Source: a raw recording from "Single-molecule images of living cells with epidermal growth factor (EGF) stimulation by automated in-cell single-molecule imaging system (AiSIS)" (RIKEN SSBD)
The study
An automated microscope finds, focuses on and images cells across the inner 60 wells of a 96-well plate, one short movie per well, in sequence on one day (inferred from file names); 33 wells are available. In the group's paper on this system, CHO-K1 (Chinese hamster ovary) cells expressing human EGFR-GFP were serum-starved, and a robot added EGF (up to 60 nM) or mock solution.

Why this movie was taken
It is one field, from well E2, in that plate-wide collection of receptor behaviour at the membrane. Grey is EGFR-GFP in the basal plasma membrane, by TIRF with 488 nm light (label and optics inferred from the paper). A spot may be one receptor, a cluster or unresolved neighbours. Single panel, 37 µm across, 0.072 µm per pixel; 100 consecutive frames, 33 ms apart, 0 to 3.3 s. EGF dose or mock, and time since addition, are unknown; no addition is recorded during the movie. Frames were 8-bit scaled (brightest spots may be clipped), lightly smoothed and shown at one fixed contrast, without time binning or photobleaching correction. Brightness cannot be compared between movies.

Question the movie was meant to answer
How are EGFR-GFP spots distributed in the basal membrane, and how do their positions, brightness and number behave over 3.3 s?

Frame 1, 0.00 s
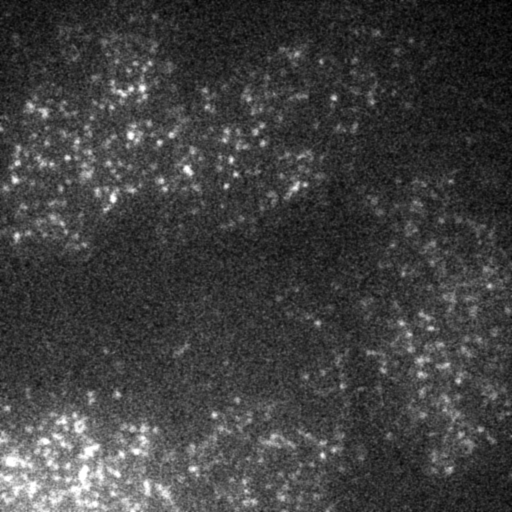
EGFR is a receptor tyrosine kinase that spans the plasma membrane. Without ligand it diffuses as monomers and preformed dimers, in proportions that differ between studies of CHO cells (PMC6650801). EGF favours dimers in which the kinases activate each other, and phosphorylated tails then recruit adaptors such as Grb2. In other work, active receptors also slow, cluster and enter clathrin-coated pits, although immobilisation in pits does not strictly require ligand (PMC4648588). This movie probes the opening of that pathway through receptor position, mobility and brightness in the basal membrane, within about 100 nm of the glass. At 33 ms per frame it can follow diffusion and bleaching, but 3.3 s is too short to follow most endocytic events from start to finish.

At this moment EGFR-GFP occupies several separate patches of basal membrane, probably parts of three or four cells. One cell carries receptors so densely that its spots merge, while its neighbours show mostly separable spots, probably reflecting uneven expression or closer adhesion. The zone between them has few spots, but a faint haze fills it, brightens toward the dense cell and its neighbour, and stops at a fine beaded edge facing the right-hand cell. Much of this zone is therefore probably cell membrane lifted near the limit of the evanescent field, rather than bare glass. Within each patch, spots differ widely in brightness, consistent with single receptors alongside clusters or unresolved neighbours; short linear rows may follow membrane edges or folds. One frame cannot reveal mobility, nor whether EGF is bound.

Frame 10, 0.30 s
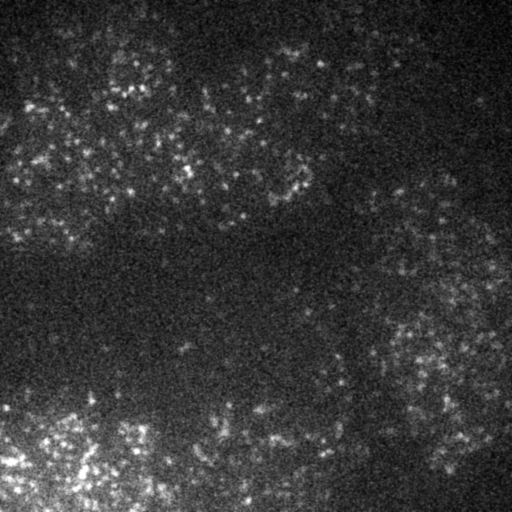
EGFR-GFP now separates into two behaviours: some receptors stay put while many others rearrange within 0.3 s. In the upper cell, a short row of spots, a bright paired spot and a curved group along the lower margin keep their places. They are probably held by cytoskeletal corrals, clathrin structures or membrane folds; confinement alone does not show EGF binding. Many dimmer spots between them cannot be matched across the interval, as expected if receptors diffuse a few tenths of a micrometre, although bleaching and blinking add to the turnover.

Signal also falls in all the cells, and the dense cell's spots are becoming easier to separate. Such a rapid, shared loss fits GFP photobleaching better than endocytosis. One bright spot in the upper cell fades within about 0.1 s, whereas a marginal one dims later, so the receptors they contain either bleached or dispersed.

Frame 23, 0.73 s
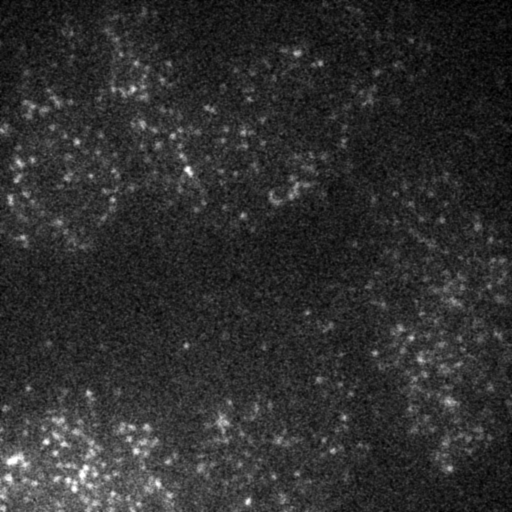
EGFR-GFP keeps thinning among both mobile and held receptors, so the longest-lived sites stand out more. In the upper cell, many dim spots inside the left-hand patch disappear over 0.4 s, leaving survivors more noticeable along its rounded rim. That rim probably marks a contact edge or membrane fold where receptors are retained; the pattern does not require receptors to have migrated there.

The bright pair stays put and bright throughout, consistent with a confined cluster carrying several GFPs, although its peak saturates the recording and could hide partial bleaching. By 0.70 s a beaded line roughly 2 to 3 µm long runs from this pair into the cell, perhaps receptors along a fold or filament, perhaps chance alignment. The short row loses spots at one end within a single frame near 0.53 s while others remain. One spot near the lower margin holds position until about 0.63 s, then drops to half its brightness within 0.1 s. Loss without prior movement suggests bleaching of one or a few GFPs, though departure from the evanescent field is possible. The curved marginal group persists but rearranges internally.

The continued decline in every cell supports bleaching over ligand-driven internalisation; EGF occupancy remains undetermined.

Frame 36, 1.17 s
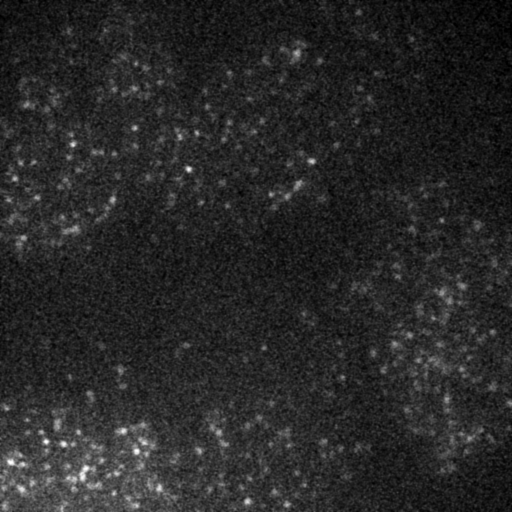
The edges of the upper cell now look more like sites where EGFR-GFP exchanges than places where the same receptors stay anchored. Along the left patch's rounded rim, the outer side fades by about 0.93 s, while its inner arc and lower side become continuous lines by 1.10 to 1.17 s. The marginal group changes from a hook to a straighter line, and a bright spot appears beside it at about 1.07 s. Receptors are probably diffusing along or through persistent folds or contacts, although changes in membrane height could also alter their signal.

One spot inside the patch can be followed as it shifts only about 0.3 µm over 0.43 s, suggesting slow or hindered diffusion. The bright pair draws into a single focus at 0.80 to 0.83 s, while its peak dips by only about a sixth, and this focus then wanders within about 0.3 µm. Its receptors therefore probably share one small confinement zone, although the loss of one GFP beside a brighter neighbour could look similar. The row above it has dimmed and lost one end, and the wider decline still fits bleaching.

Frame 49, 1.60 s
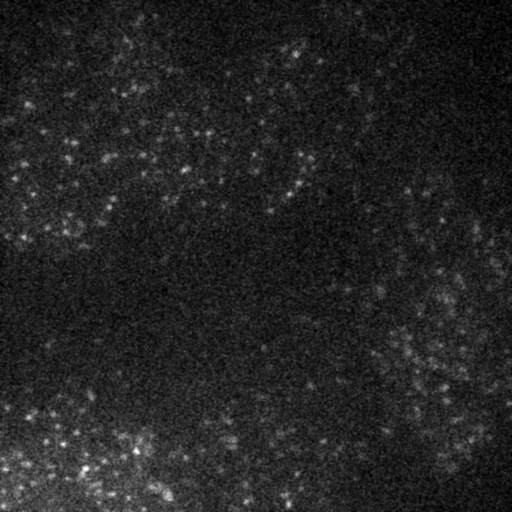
EGFR-GFP keeps exchanging along fixed membrane features while a few receptors or clusters stay trapped. The upper cell's left rim holds its course, but its continuous arc breaks into separate spots by 1.60 s. The marginal group likewise passes from a nearly unbroken line at 1.47 s to a row of discrete spots along the same path. Such persistent paths with changing occupants fit receptors moving along folds or adhesion edges, with bleaching thinning them.

The brightest spot in the upper cell's interior, formerly the bright pair, stays put through 1.47 s, then dims and elongates by 1.60 s. Partial bleaching, separation of neighbouring receptors or loosened confinement could explain this. Several bright spots in the dense cell keep their positions, suggesting trapping there too.

At that cell's edge, a site already marked by spots since the first frame brightens into a short streak around 1.37 to 1.40 s and becomes a compact group by 1.60 s. A standing fold or protrusion has probably moved closer to the glass, or more receptors have entered it; nothing here identifies it as endocytosis.

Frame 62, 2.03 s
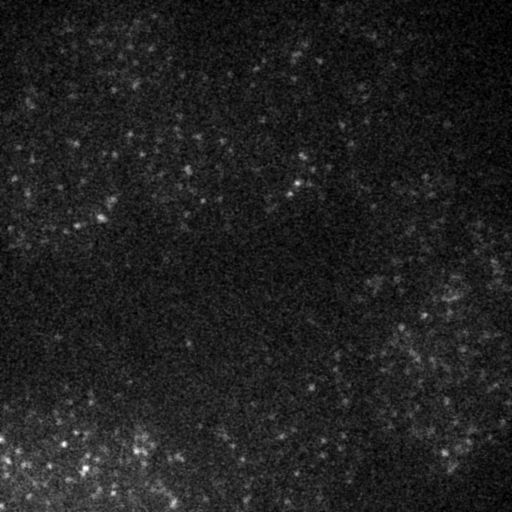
EGFR-GFP along the upper cell's left rim is being redistributed on a sub-second scale. The short marginal row broadens into a patch by about 1.80 s, then narrows by 2.03 s to a bright focus with a few spots trailing along the lower rim. Meanwhile, the ring-like group beside it gives way to a thin line from about 1.80 s. Receptors gathering in a fold could produce this, but so could membrane settling closer to the glass or its edge shifting; the focus need not be a signalling cluster.

The interior spot that dimmed at 1.60 s brightens again by 1.73 s without leaving its place, so that dip was not simply permanent bleaching; blinking, height changes or neighbours crossing fit better. It then fades and elongates again. Nearby, one of two spots about 0.7 µm apart dims by about half by 2.03 s while its partner remains, which bleaching, blinking or departure could each explain. In the dim zone, a spot returns by 1.87 s to a site that had been dark for about 0.3 s, so either its GFP blinked or another receptor reached the same place.

Several spots in the dense cell stay trapped as the overall decline continues, leaving EGF occupancy unresolved.

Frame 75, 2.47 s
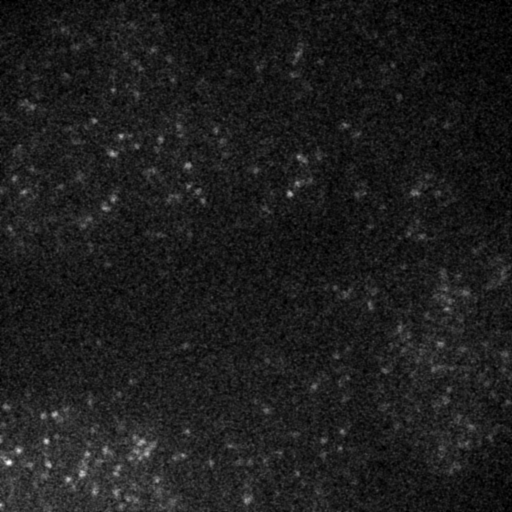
EGFR-GFP keeps shuffling within fixed membrane domains. In the dense cell, one group about 2 µm across holds its place while its spots rearrange: a few bright ones near 2.10 to 2.17 s become several dimmer ones by 2.47 s. This fits receptors jostling inside a fold or crowded corral, with bleaching, rather than a rigid cluster. Beside it, a spot that has stayed within about 0.15 µm since the first frame goes dark between 2.13 and 2.27 s, as bleaching of a trapped receptor or cluster would produce. The streak at that cell's edge fades almost completely by about 2.3 s. Along the upper cell's left rim, the bright focus heads a beaded line through 2.13 s, then fades by about 2.27 s, leaving a sparse row on the same path, which argues against a stable signalling cluster.

The dim zone between cells also carries spots. One stays within about 0.3 µm, dipping near 2.17 s and returning; another is visible from about 2.13 to 2.40 s, then gone. Part of this zone is therefore probably membrane, although GFP stuck to glass could also contribute.

The upper cell's bright interior focus fades, stretches into two spots near 2.23 s and tightens into one bright spot at 2.30 s, so its receptors rearrange within a lasting site. Bleaching continues.

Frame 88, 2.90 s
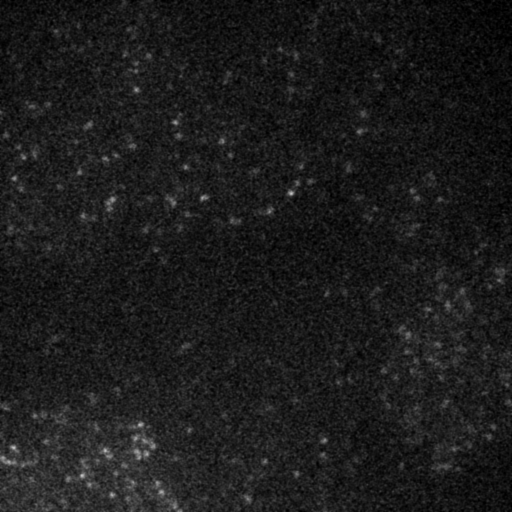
EGFR-GFP keeps its familiar tracks while its occupants rearrange, most clearly in the upper cell. Two resolved spots on its lower left side merge into a diagonal streak by 2.60 s, the streak reaches roughly 2 µm at 2.77 s, and it returns to a small cluster by 2.90 s. Receptors sliding along a fold, or a fold briefly flattening onto the glass, would explain this; the reversal argues against lasting assembly. On the same cell's lower margin, one focus stays put while spots now extend the line for several micrometres, so the edge guides or retains receptors.

The interior spot nearly disappears at 2.77 s and returns in place at 2.83 s, favouring GFP blinking, or a second receptor entering the site, over permanent bleaching or endocytosis.

At the dense cell's edge, the faded streak returns along its old path from about 2.57 s and is a clear line by 2.80 s, so a standing fold or protrusion is refilling with receptors or touching the glass again. The same cell's 2 µm group opens into a loose ring, further evidence against a rigid cluster. In the dim zone, a new stationary spot lasts about 0.2 s and an earlier site lights up again; their origin is uncertain. Overall thinning still fits bleaching.

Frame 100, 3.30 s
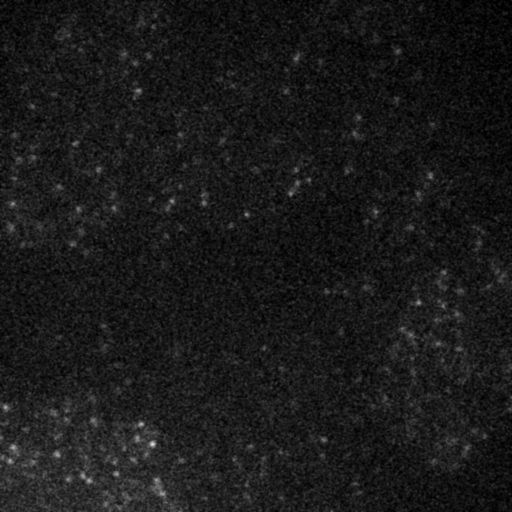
EGFR-GFP ends the movie with receptors still rearranging around persistent membrane sites. In the upper cell, the small cluster on the lower left spreads by 2.97 s, stretches into a streak by 3.10 s, then resolves into a fading pair at the same place. Two nearby groups also change shape without leaving; one turns from a short, broadly horizontal spot into a vertical pair 0.6 to 0.8 µm apart. Receptors are probably shifting within folds or corrals, although bleaching and blinking of unresolved neighbours could mimic movement. The long-lived interior spot, which had recovered from its earlier dips, declines from about 2.97 s and is dark from about 3.13 s to the end, as bleaching of its last GFPs would produce.

The lower-margin focus stays put but dims, while most of the spots extending from it are lost, so that extension was brief. The dense cell's ring collapses to a few bright spots, yet several neighbours barely move from 2.90 to 3.30 s, indicating continued trapping. The streak at its edge is also present again at the end, marking a lasting structure.

Overall, the movie shows mobile and confined EGFR pools, with shared signal loss best explained by bleaching. Without a known dose or a control, neither confinement nor clustering establishes EGF activation.

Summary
EGFR diffuses in the plasma membrane; EGF promotes receptor dimers whose kinases activate each other and start signalling. In other work, active receptors slow, cluster and enter endocytic pits, but receptors also become immobile in clathrin-coated pits without ligand (PMC4648588).

At 0.00 s EGFR-GFP covers basal patches of probably three or four cells, most densely in one. By 0.30 s about 60% of the dimmer spots in the upper cell cannot be matched in place, as expected for mobile receptors, whereas about 70% of the brightest hold their places. Along the upper cell's rims, spots merge into lines and separate again on nearly fixed paths (0.73 to 2.90 s), probably because receptors exchange along folds or adhesion edges. Some spots dim and recover in place, as blinking, refilling of the site or small height changes would produce. A group about 2 µm across in the dense cell keeps its place while its spots rearrange, forming a loose ring by 2.90 s. Signal falls in every cell with a similar time constant of about 1.4 to 1.6 s, and in the dim areas too, best explained by photobleaching; receptor loss by internalisation is not shown.

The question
The movie answers it partly. EGFR-GFP is unevenly distributed between cells and enriched at some edges (0.00, 0.73 s). Its positions are mixed: the upper cell's lower-margin site and several dense-cell sites stay occupied throughout, whereas most dim spots turn over. Spots followed for at least ten frames give a median diffusion coefficient near 0.05 µm²/s, with about a third nearly immobile, but such tracking favours slow, bright spots. Brightness varies widely and fluctuates; the upper cell's bright interior pair becomes one focus near 0.83 s, dims and recovers several times, and is dark from about 3.13 s. Spots above a fixed brightness fall to about 30% of their starting number by 3.0 s. Without a bleaching correction, oligomer size and true receptor loss remain unknown. With dose and timing also unknown, the movie cannot show whether EGF changed any of this.

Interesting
1. The dense cell's edge carries spots or a streak at one site from 0.00 s; the streak is strong from about 1.4 to 2.0 s, nearly gone at 2.3 s and back from about 2.6 to 3.3 s. A persistent fold or protrusion may repeatedly fill with receptors or touch the glass. High confidence in the recurrence, low in the cause. Test with a membrane dye and interference reflection microscopy.

2. Receptors form micrometre-scale rings, in the upper cell at 1.60 s and the dense cell near 2.90 s. Rims of membrane contacts or actin corrals could arrange them, but chance alignment is possible. Low confidence. Test with actin, clathrin and adhesion markers, and against randomised spot positions.

3. The dim zone has a haze that brightens toward the dense cell and its neighbour and ends at a beaded edge, and one site within it is occupied again and again from 0.00 to about 3.2 s, with a dark gap at 1.57 to 1.83 s. The zone is probably lifted membrane with a few contact points where receptors appear, although GFP stuck to glass could mimic a fixed site. Moderate confidence in the membrane, low in the contacts. Test with varied TIRF angle, interference reflection microscopy and untransfected cells.

